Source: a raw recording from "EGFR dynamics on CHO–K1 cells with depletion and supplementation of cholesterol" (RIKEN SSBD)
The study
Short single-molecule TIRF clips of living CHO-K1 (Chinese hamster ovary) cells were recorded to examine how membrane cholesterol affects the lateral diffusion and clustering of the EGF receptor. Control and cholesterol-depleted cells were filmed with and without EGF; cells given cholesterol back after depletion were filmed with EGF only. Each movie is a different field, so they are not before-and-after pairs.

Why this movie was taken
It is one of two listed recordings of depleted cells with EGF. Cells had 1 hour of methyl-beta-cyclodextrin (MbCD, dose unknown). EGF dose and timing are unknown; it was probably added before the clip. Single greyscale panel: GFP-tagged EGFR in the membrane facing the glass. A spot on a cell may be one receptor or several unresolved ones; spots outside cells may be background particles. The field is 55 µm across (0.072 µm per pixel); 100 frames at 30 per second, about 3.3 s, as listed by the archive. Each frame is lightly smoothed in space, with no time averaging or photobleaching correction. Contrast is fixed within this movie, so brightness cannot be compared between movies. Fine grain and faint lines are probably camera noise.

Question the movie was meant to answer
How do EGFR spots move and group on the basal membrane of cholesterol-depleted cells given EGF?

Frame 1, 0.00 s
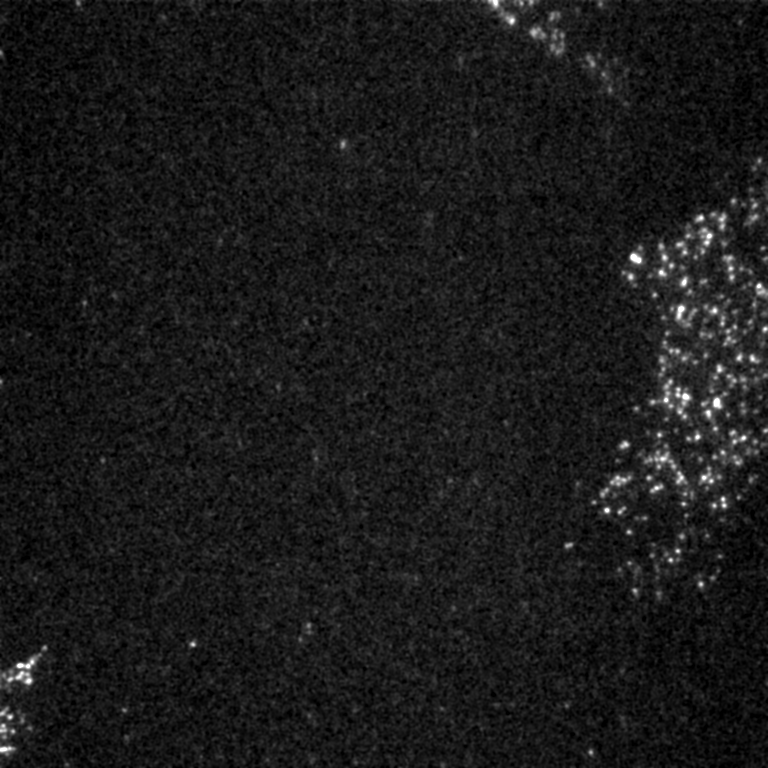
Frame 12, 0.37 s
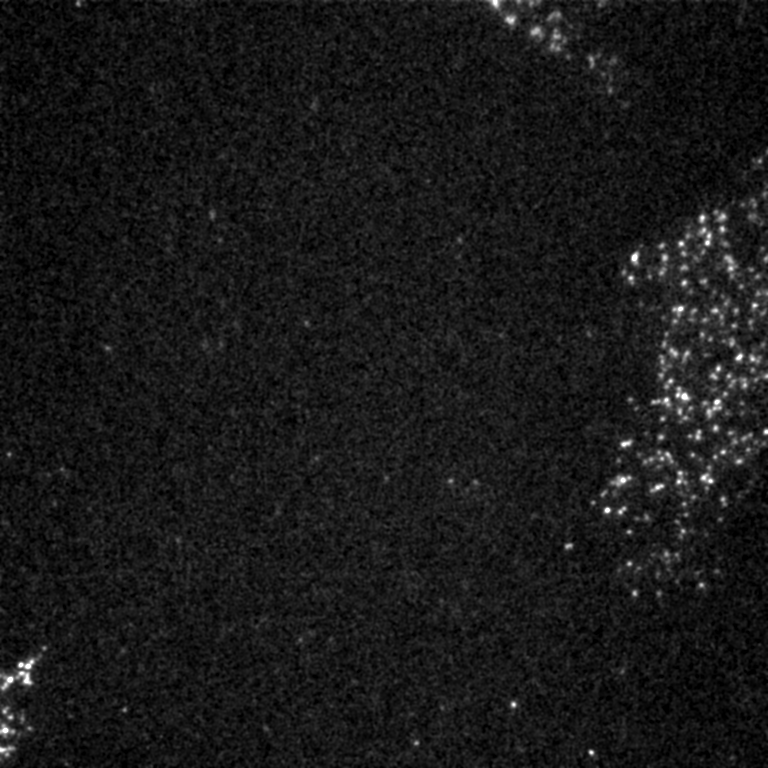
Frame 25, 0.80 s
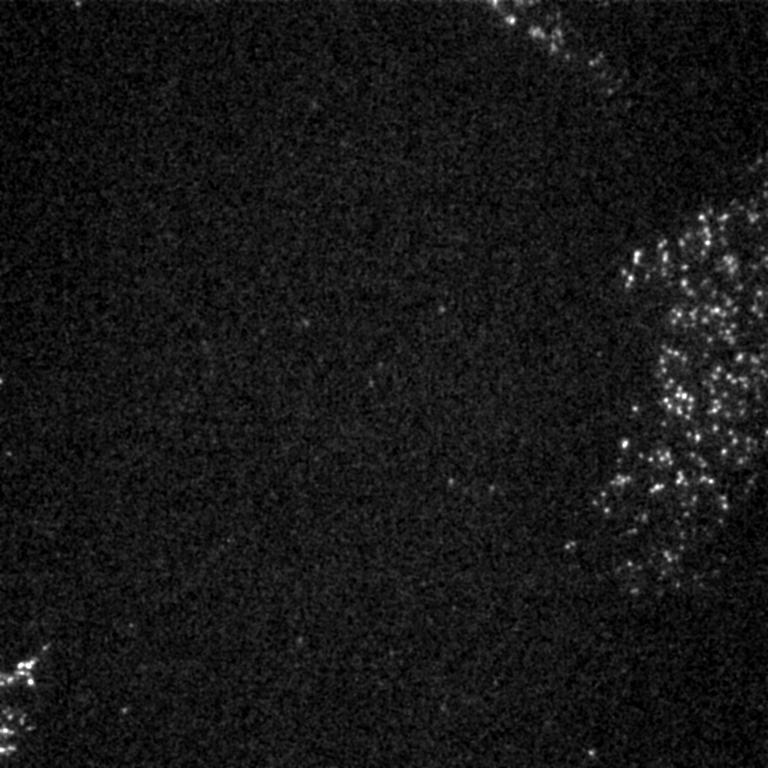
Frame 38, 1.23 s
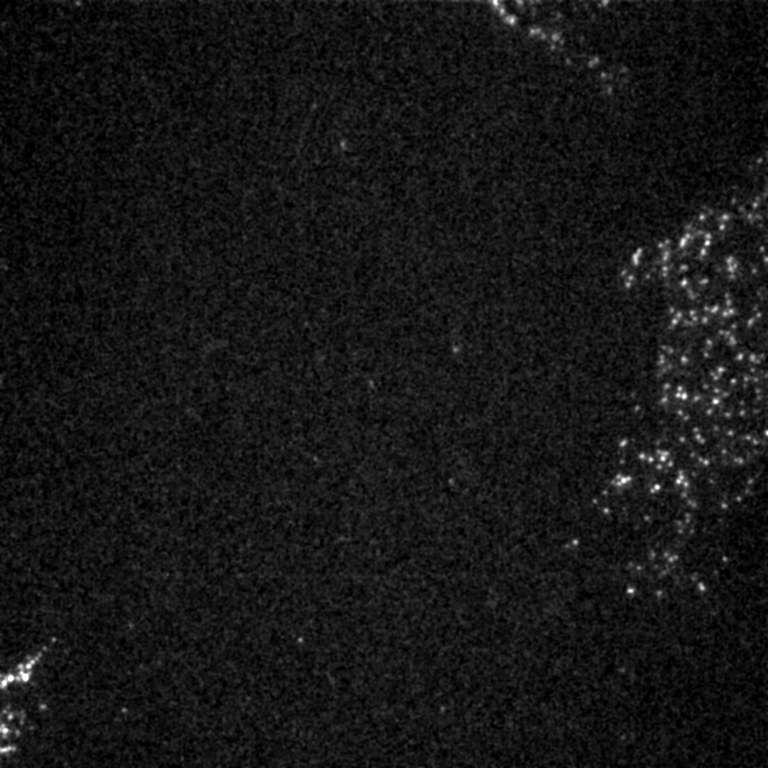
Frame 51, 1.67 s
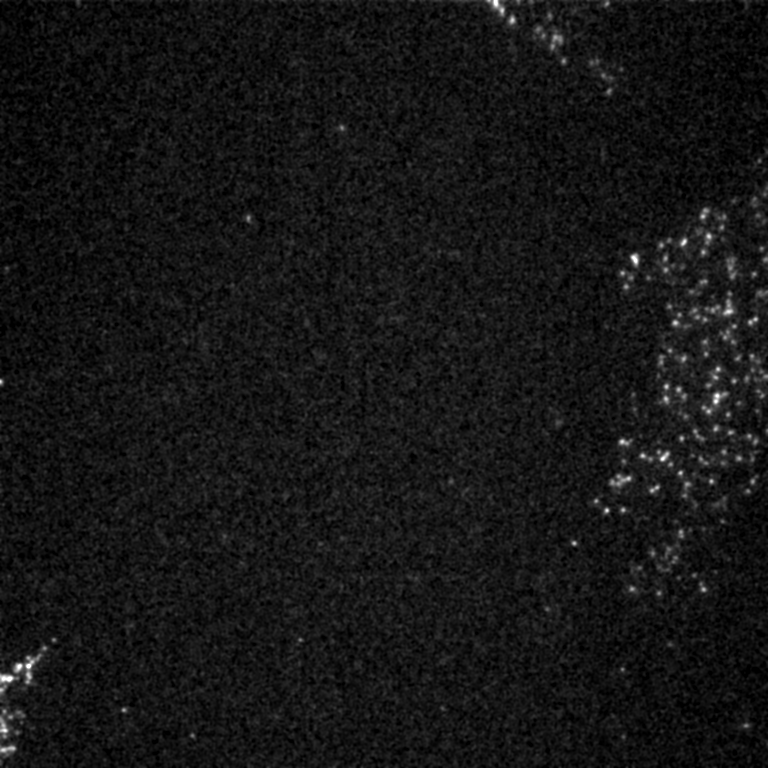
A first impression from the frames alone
Total signal falls far more than spot number, as if many spots began as multi-GFP assemblies or a diffuse pool disappeared. The notes record about 70% signal loss but only about 30% spot loss by 3.30 s. If both hold, mean signal per remaining spot fell to roughly 0.3/0.7, or about 43%. A population of single GFPs should lose spots about as fast as signal. The mismatch therefore suggests that many spots held several receptors at the start, that arriving receptors refilled sites, or that a diffuse mobile pool bleached while confined receptors stayed visible. This bears directly on the clustering question, which spot brightness alone could not settle. A detection threshold that adapts as the background falls could produce the same mismatch.

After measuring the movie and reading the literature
Receptor spots bleach mostly like single molecules
Counted with one fixed cut-off, the glowing receptor spots on one cell disappear almost as fast as the cell's total glow, as mostly single fluorescent tags burning out would do, so the claimed mismatch came largely from how spots were counted; a minority of spots may hold two tags.

What is missing comes first. No film of a single-GFP standard exists in this dataset, so the number of GFPs per spot cannot be calibrated, and the main result rests on one cell.

The first reader argued from a 70% fall in light and a 30% fall in spots that many spots began as multi-GFP assemblies, or that a diffuse pool vanished. Those sizes do not hold. Signal falls to 0.42 of its start, or 0.39-0.48 for other backgrounds. With a fixed 5-sigma threshold, spots fall from 184 to 99, to 0.54. The gap is real but small, 0.12 (CI 0.08-0.17), and remaining spots keep 90% of their brightness, not 43%. Thresholds that follow each frame's contrast give spot ratios of 0.62-0.80, so threshold choice probably made most of the claimed mismatch.

Simulated single receptors, bleached to the same total and passed through the same detector, gave spot ratios of 0.51-0.56 with amplitude 0.94-0.95. All-dimers gave amplitude 0.64-0.80. Signal between spots fell to 0.41, in step with the cell, so no diffuse pool was lost selectively.

A minority of double spots probably exists. Among 33 bright early tracks the median fell to 0.65 of starting intensity, below all 16 monomer simulations (0.82±0.06) and equal to a 20% two-emitter mix. Placing single receptors in realistic crowds did not reproduce it. Two bound receptors and two neighbours below the optical limit look the same.

Several measurements cut against a clean reading. Of 45 monotone sites, 23 needed more than one step. Step totals fit no simulated case: static monomers give too few and moving ones too many. In the first 27 frames the bright decline exceeds even the 20% mix, on 14 tracks. Bright fixed sites lost more light than simulated ones.

The small gap occurs in 5 of 5 other movies, though barely (0.03) in the control without EGF. Bright-track decline does not follow EGF or cholesterol: the control without EGF gave 0.74 and control with EGF 0.89. No treatment effect is claimed.

The archive's processing can contribute. Smoothing merges neighbours, and display clipping affected 0.5% of early cell pixels, which hides some early brightness and slightly understates both signal loss and doubles. The files are 8-bit and contrast-scaled; all frames were used and none averaged in time.

The source paper was not found. The nearest opened paper, PMC6650801, already describes EGFR-eGFP in CHO cells as mostly monomers with fewer dimers and oligomers. What remains is ordinary photobleaching with some double spots.

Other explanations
1. Most spots multi-GFP: not favoured. Predicts amplitude 0.64-0.80 (seen 0.90) and almost no one-step losses (seen 48% of 31). About 10%; fixed-site step totals alone could not exclude it.
2. A diffuse pool lost selectively: not supported; between-spot ratio 0.41 equals whole-cell 0.42. Spot tails contaminate that compartment. About 5%.
3. Refilling, arrivals or unblinking as the main cause of the residual gap: 175 new tracks of 5+ frames after frame 5, versus 49-148 in non-blinking monomer simulations and about 300 with blinking. Arrival cannot be told from reappearance. About 15%.
4. Threshold choice behind the first reader's 30%: adaptive cuts give 20-38% loss and a 3-sigma fixed cut 35%. Likely (about 80%), but the threshold used in the notes is unknown.
5. Non-random crowding of single receptors instead of doubles: placing monomers on a finer map of the real signal gave bright median 0.81±0.06, not 0.65. Tighter co-confinement below the optical limit remains open.

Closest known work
- PMC6650801 (opened, passages), nearest: EGFR-eGFP in CHO cells by FCS/FRAP; apparent brightness unchanged by EGF. Its introduction cites about 70% monomer, 20% dimer, 10% oligomer in unstimulated CHO cells, and more oligomerisation after MbCD. Same receptor, tag and cell type; different method. Nothing is left as new except the spot-versus-signal bleaching budget of this one cell.
- PMC9131850 (opened, passages): EGFR-GFP TIRF stepwise bleaching in SW620 cells with an in vivo single-GFP calibration; clusters with mode six before EGF. Same principle, different cells, much larger clusters.
- PMC4919887 (opened, passages): EGFR tracking after 1 h of 7.5 mM MbCD with quantum dots in HeLa, A431, MCF12A. Same perturbation, no GFP bleaching.
- PMC4432300 (search opening only): eGFP-tagged EGFR largely monomeric in the basal state.
- PMC4648588 (search opening only): immobile EGFR aggregates in clathrin-coated pits.

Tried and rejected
- Seven background regions; none gives 0.30.
- Fixed versus adaptive thresholds.
- Monomer, dimer-mix, trimer and Poisson simulations; motion and blinking; wider brightness spread, which gave 0.91±0.07 and not the bright-track decline; clustered placement.
- EGF-specific doubles: rejected after testing all six movies. The apparent contrast with MbCD no EGF is one cell against one cell.
- Fixed-site step counting as stoichiometry: rejected.
- The monomer model also misfits the other 100-frame movie in part: spot ratio 0.54 real, 0.63 simulated.
- Repeated or spliced frames: not indicated, frame differences are steady at 9.6-10.3.
- Not possible here: monomeric-GFP calibration and raw camera data.

